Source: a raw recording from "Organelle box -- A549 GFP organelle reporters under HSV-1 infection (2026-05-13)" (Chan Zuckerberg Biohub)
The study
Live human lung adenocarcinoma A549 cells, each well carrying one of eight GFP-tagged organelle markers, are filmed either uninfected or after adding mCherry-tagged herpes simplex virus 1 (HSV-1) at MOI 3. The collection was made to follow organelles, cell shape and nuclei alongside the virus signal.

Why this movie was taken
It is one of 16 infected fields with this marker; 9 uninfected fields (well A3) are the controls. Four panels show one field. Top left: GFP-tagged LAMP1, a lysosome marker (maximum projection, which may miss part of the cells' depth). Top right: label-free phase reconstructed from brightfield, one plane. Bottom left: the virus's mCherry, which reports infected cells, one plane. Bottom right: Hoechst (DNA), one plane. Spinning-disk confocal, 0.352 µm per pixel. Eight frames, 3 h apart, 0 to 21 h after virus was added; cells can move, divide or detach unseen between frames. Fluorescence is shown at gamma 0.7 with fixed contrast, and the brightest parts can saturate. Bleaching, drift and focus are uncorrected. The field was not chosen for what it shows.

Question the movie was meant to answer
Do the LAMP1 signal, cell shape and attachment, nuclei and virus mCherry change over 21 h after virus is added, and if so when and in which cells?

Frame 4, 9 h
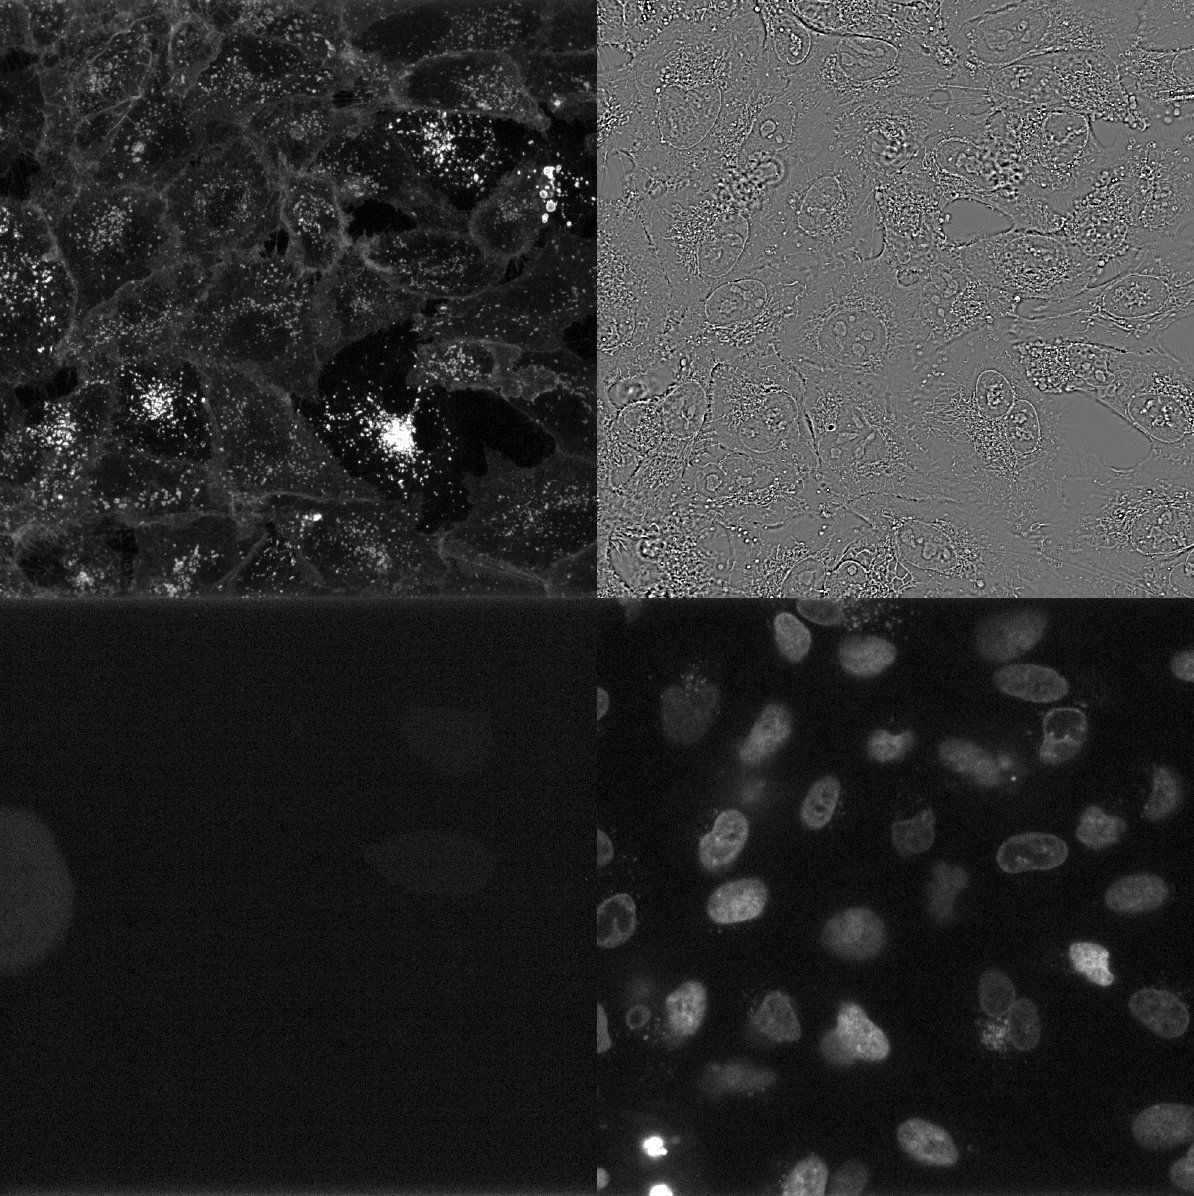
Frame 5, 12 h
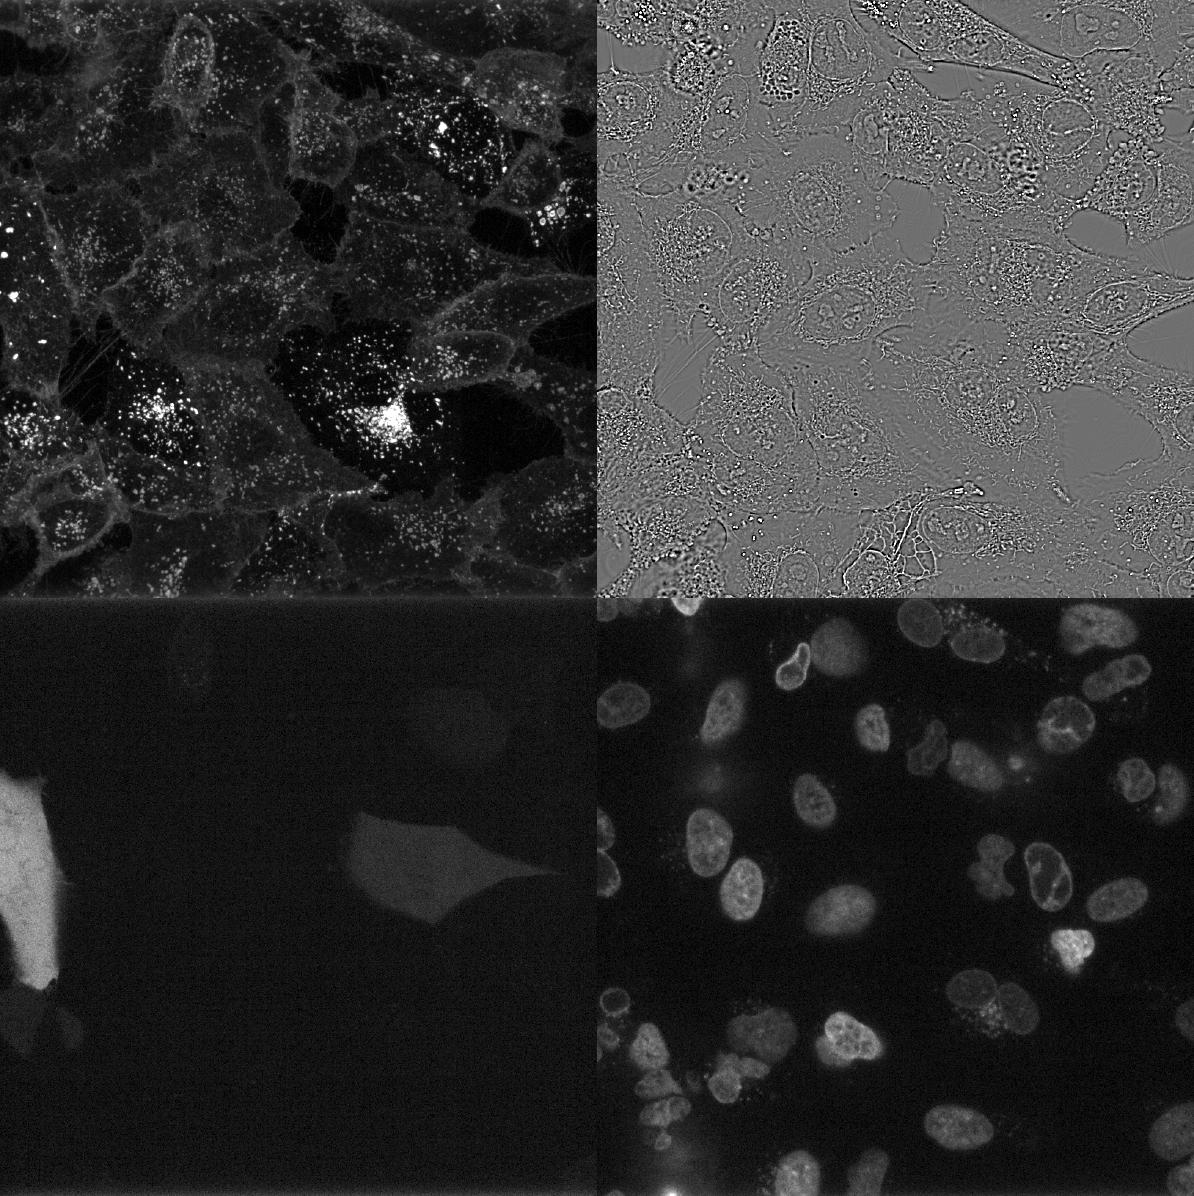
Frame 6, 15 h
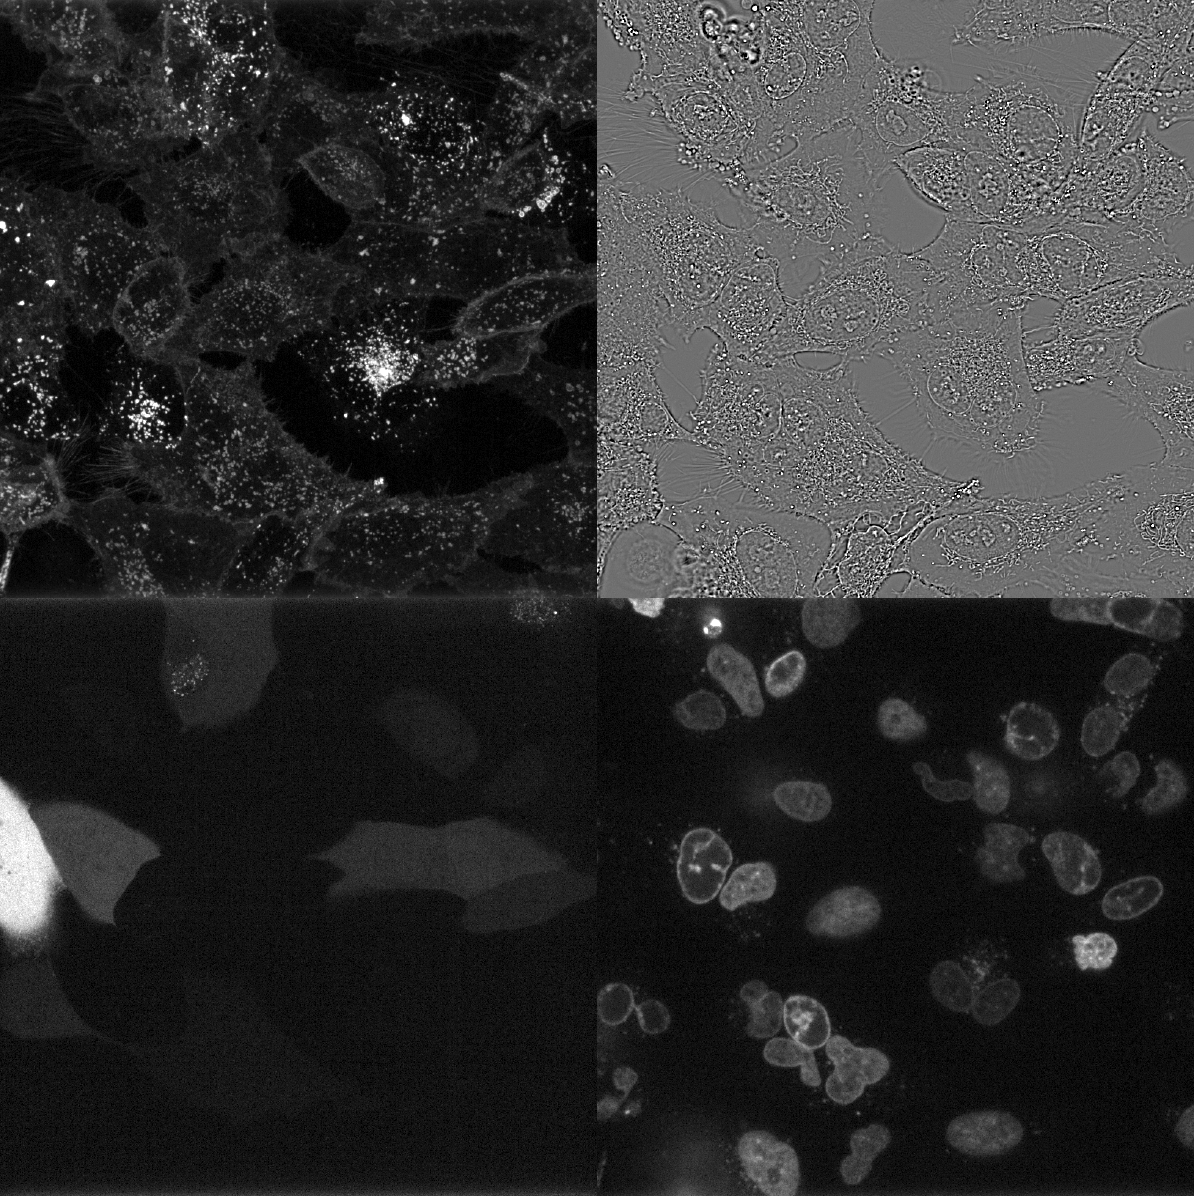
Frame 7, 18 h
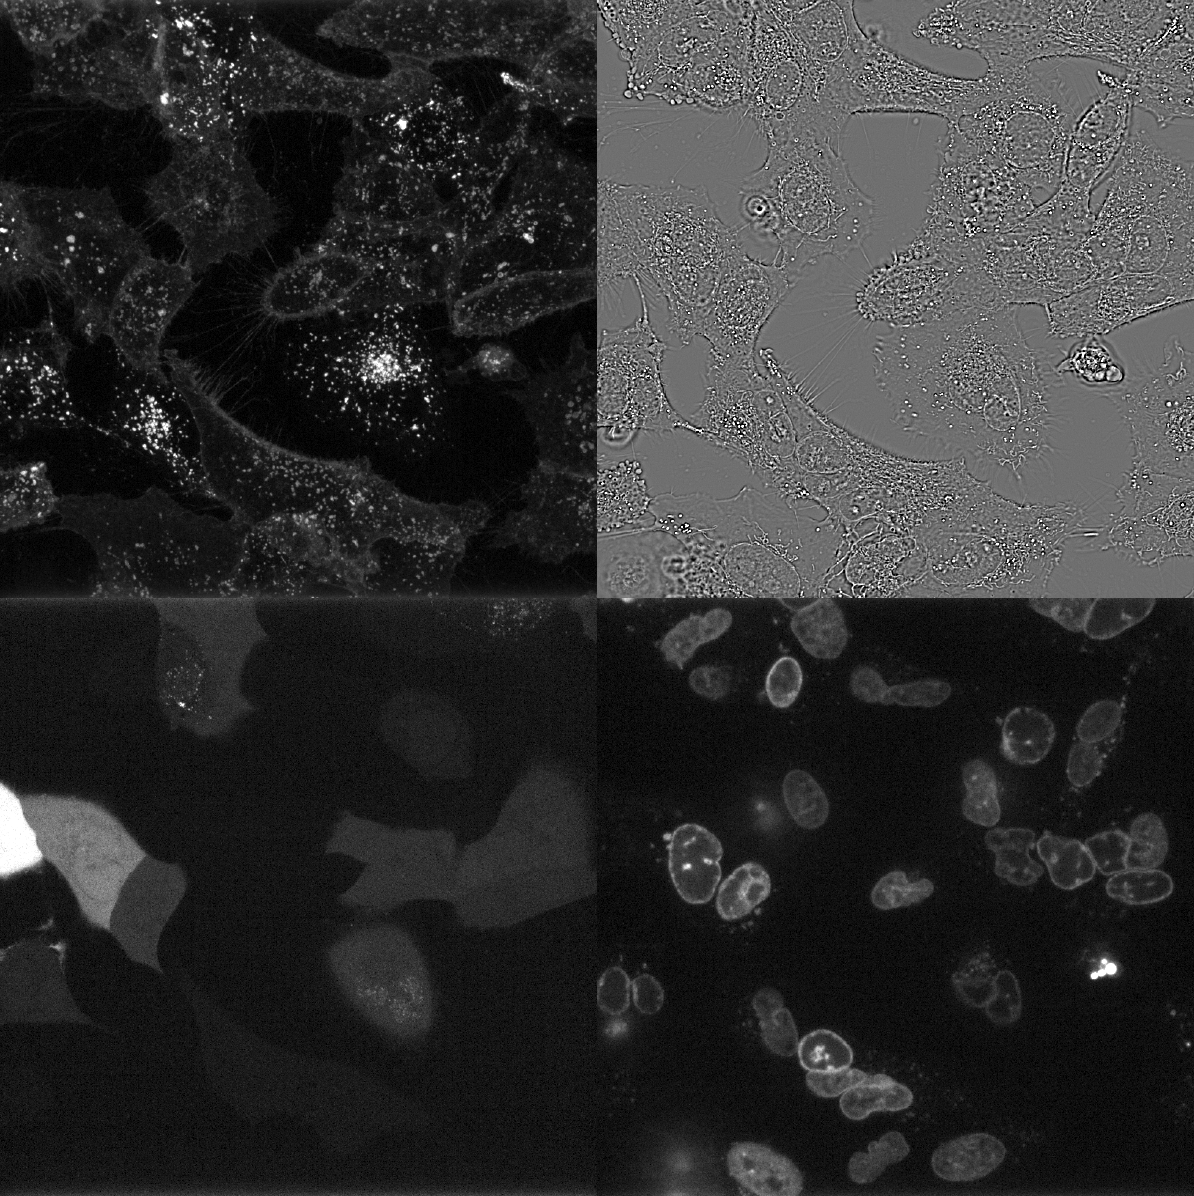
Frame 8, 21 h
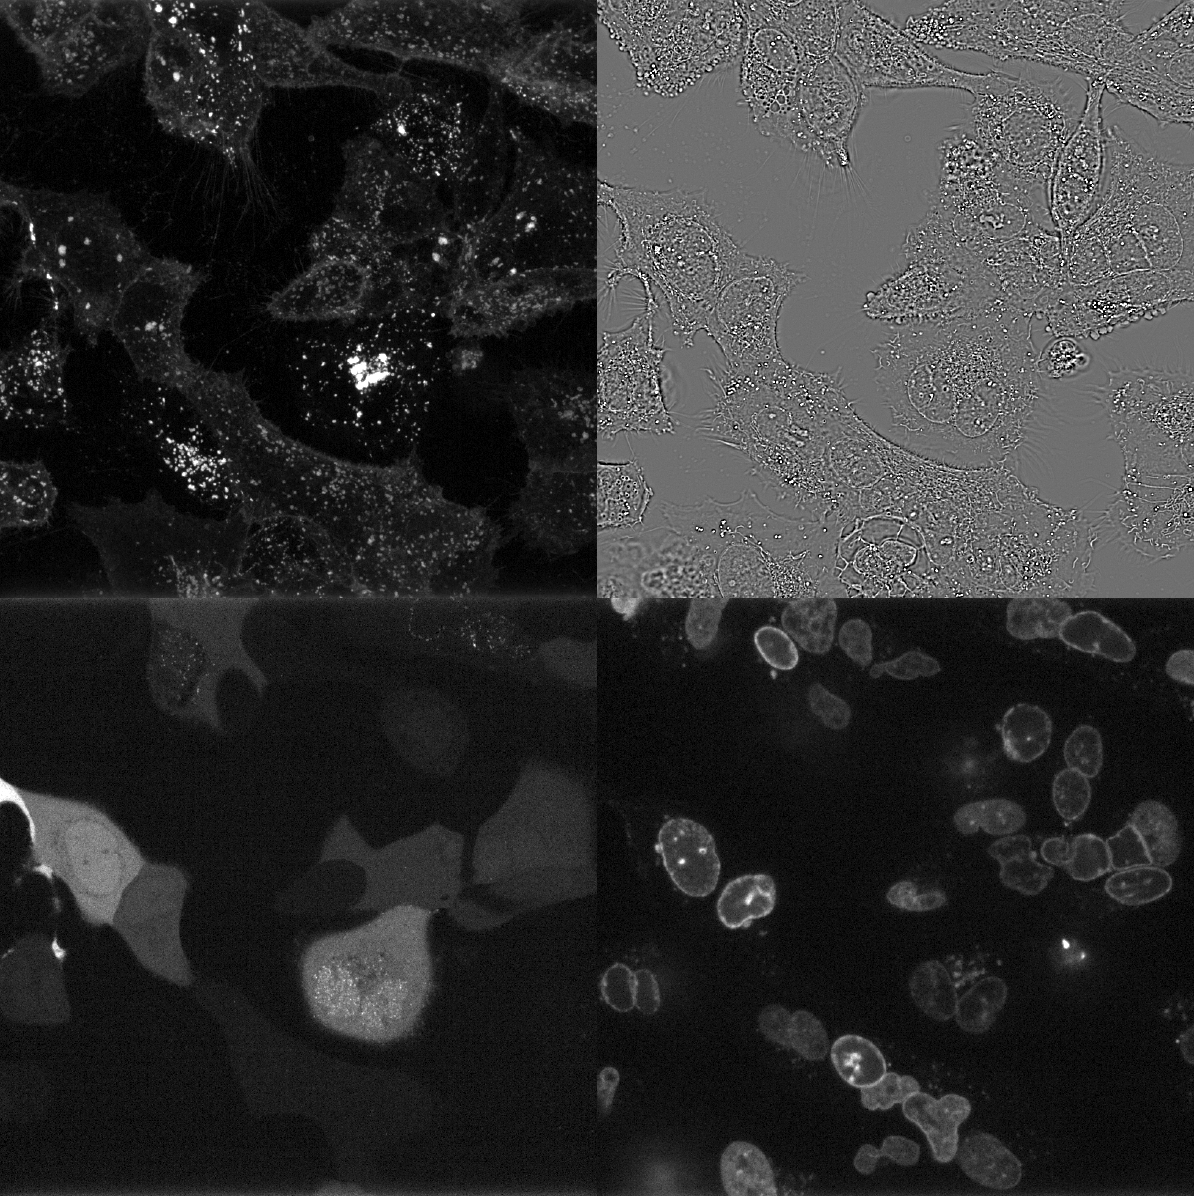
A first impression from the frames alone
Two reporter forms in one infected field: nuclear mCherry puncta in a weak diffuse background, or bright even mCherry without clear puncta. Seen: the compact cell near the top is faint at 12 h. At 15 to 21 h its mCherry is mainly puncta over and around its nucleus, while the cell abutting it is evenly filled and brighter. The left-edge cell and its neighbour reach far higher levels but look diffuse, and the binucleate cell shows both forms. Puncta therefore do not simply follow amount of reporter or time since onset. Established: some tagged herpesvirus capsid proteins gather in nuclear assemblies. Inference: the cells may be at different stages (structural proteins made or not), the stock may hold variants that express free and fused reporter, with the binucleate cell carrying both, or some cells may aggregate the reporter. The record does not say what mCherry is attached to.

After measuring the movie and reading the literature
Red virus signal: even, or dotted nuclei
In a well given red-tagged herpes virus, most red cells were evenly filled, but three cells in one of four fields showed red dots in their nuclei, and in one frame such dots outlined a neighbouring nucleus; the cause is untested.

What could not be tested comes first: nothing in these files shows what the mCherry is attached to, whether two viruses are present, or whether the dots are capsids. Bright cells could also conceal dots.

The observation itself holds. Three cells in the main field, of 50 mCherry-positive nuclei in four infected fields at 21 h, carry fine red dots in their nuclei; 44 nuclei have two spots or fewer. The dots appear from 12-15 h in the compact top cell and the upper-right cell, with little diffuse signal, and at 18-21 h in the binucleate cell on top of diffuse signal. An uninfected field never gave more than two detections in 107 nucleus-frames. None of the other three infected fields shows the fine form.

The reader's contrast with even cells is only partly secure. I added real dots from five sources to 30 even nuclei. In the 22 weak or moderate ones, 18 to 22 gained a detectable spot, none having had one before. In the 8 brighter ones only 0 to 6 did. The abutting even cell is thus truly different in this plane; the bright left-edge cell merely looks smooth.

Stage does not explain everything: seven weak or moderate nuclei without dots have chromatin pushed to the rim beyond the control 95th percentile. But the binucleate cell has dots without measurable rimming (1.14-1.20), which goes against reading dots as a late form in all three cells. Dots and LAMP1 do not match in four of five tests, with one borderline match in the compact cell at 18 h.

At 21 h, dots also outline one neighbouring nucleus. Its rim signal exceeds all 181 dim control nucleus-frames and is the highest of 311 infected ones, and it survives removal of the edge glow. This is one nucleus at the image edge, noticed before it was measured. It resembles incoming capsids docked at nuclear pores and so favours capsids over inert clusters, but a newly infected neighbour, a second nucleus of one cell and simple overlap remain open.

I put a mixture of fused and free reporter at about 40%, one virus at different stages at 25%, and variable clustering of one fusion at 25%. The reader's interpretation listed these options, and the data do not choose between them.

The nearest paper opened, PMC3432071, already reports variable nuclear flecks of tagged VP26 and, in a caption, capsids at the rim of a neighbouring nucleus. What is left is that both looks occur side by side in one live field. In practice, 'mCherry fills infected cells' does not describe every infected cell in this well.

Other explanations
1. One virus, different stages or timing: about 25%. For: both forms appear together in the binucleate cell; stages are known to be mixed at MOI 3. Against: 7 marginated puncta-free nuclei of mean <30; the upper-right cell shows puncta with almost no diffuse signal. Not tested: whether every cell follows one schedule (3 h gaps).
2. One tagged protein that clusters in some cells: about 25%. For: reported variable by tag, cell and time. Against: puncta at low reporter level; a ring on a neighbouring nucleus is not expected of inert intranuclear clusters. Bright even cells do not count against it, because puncta are mostly undetectable there.
3. Autofluorescent granules, debris, bleed-through or hot pixels: about 5%. Control granules are dim and perinuclear. GFP matching is absent in 4 of 5 tests but borderline in the compact cell at 18 h, and GFP is a maximum projection, so this is not fully closed.
4. Puncta outside the single mCherry plane in 'diffuse' cells: untested; about 5% as the whole explanation.
Ring only: incoming capsids in a newly infected neighbour about 45%; progeny capsids reaching a second nucleus in shared cytoplasm about 25%; overlap of cells, focus or another cause about 30%. Weak mCherry (26-28 vs 19 background grey levels) covers that nucleus and its cytoplasm, but shared cytoplasm and overlap look the same here.

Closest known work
Nearest: PMC3432071 (opened, passages), HSV-1 with mRFP/GFP/YFP on VP26. Same: nuclear flecks of capsid size and aggregates that vary with tag, cell type and time; a caption marks 'incoming capsids at the nuclear rim of a neighboring cell', so by its wording both dots and ring have a precedent (figure not viewed). Differs: fixed cells, known constructs; no mix with diffuse-only cells in the passages read. Left as new: only the side-by-side occurrence, live, in this dataset.
PMC10718459 (opened, passages): HSV-2 mCherry-VP26; wild-type capsids do not gather at the nuclear rim late, pUL16/pUL21 mutants do; incoming capsids dock at pores. Here HSV-1, not known to be mutant.
PMC5977239 (opened, passages): some earlier VP26 fusions aggregated or reverted to non-fluorescent virus. Differs: no diffuse form.
PMC4664988 (opened, passages): review of fusions, nuclear aggregates and recombination between fluorescent proteins.
PMC7948757 (opened, passages): HSV-1 stages differ between cells at each time, including MOI 3; supports the stage rival.
PMC3116869 (abstract only): deliberate PRV mix of nuclear VP26-mRFP and a cell-filling reporter; the same two looks by design.

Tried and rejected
Whole-field spot counts mix in cell edges and granules; replaced by counts in eroded nuclei. The first rim/core Hoechst ratio missed visible rims (compact cell 0.82-0.86 at 15-18 h), so it was replaced by a radial-profile index with controls. The first injection used only one, 15 h source; repeated with dimmer and later sources, which weakened the 3-spot result. Hits of 3+ spots outside the main field were viewed: B_3_6 (522,208) no puncta; B_3_6 (120,52) a smooth bright cell; B_3_0 (107,264) perinuclear granules; B_3_4 (161,55) large blobs; B_3_4 (264,582) near-saturated edge cell. Processing: gamma, 8-bit and down-sizing cannot create dots confined to certain nuclei, but they can hide dots in bright cells; the mCherry is one plane, so dots out of plane are missed; the GFP projection affects only the GFP comparison.

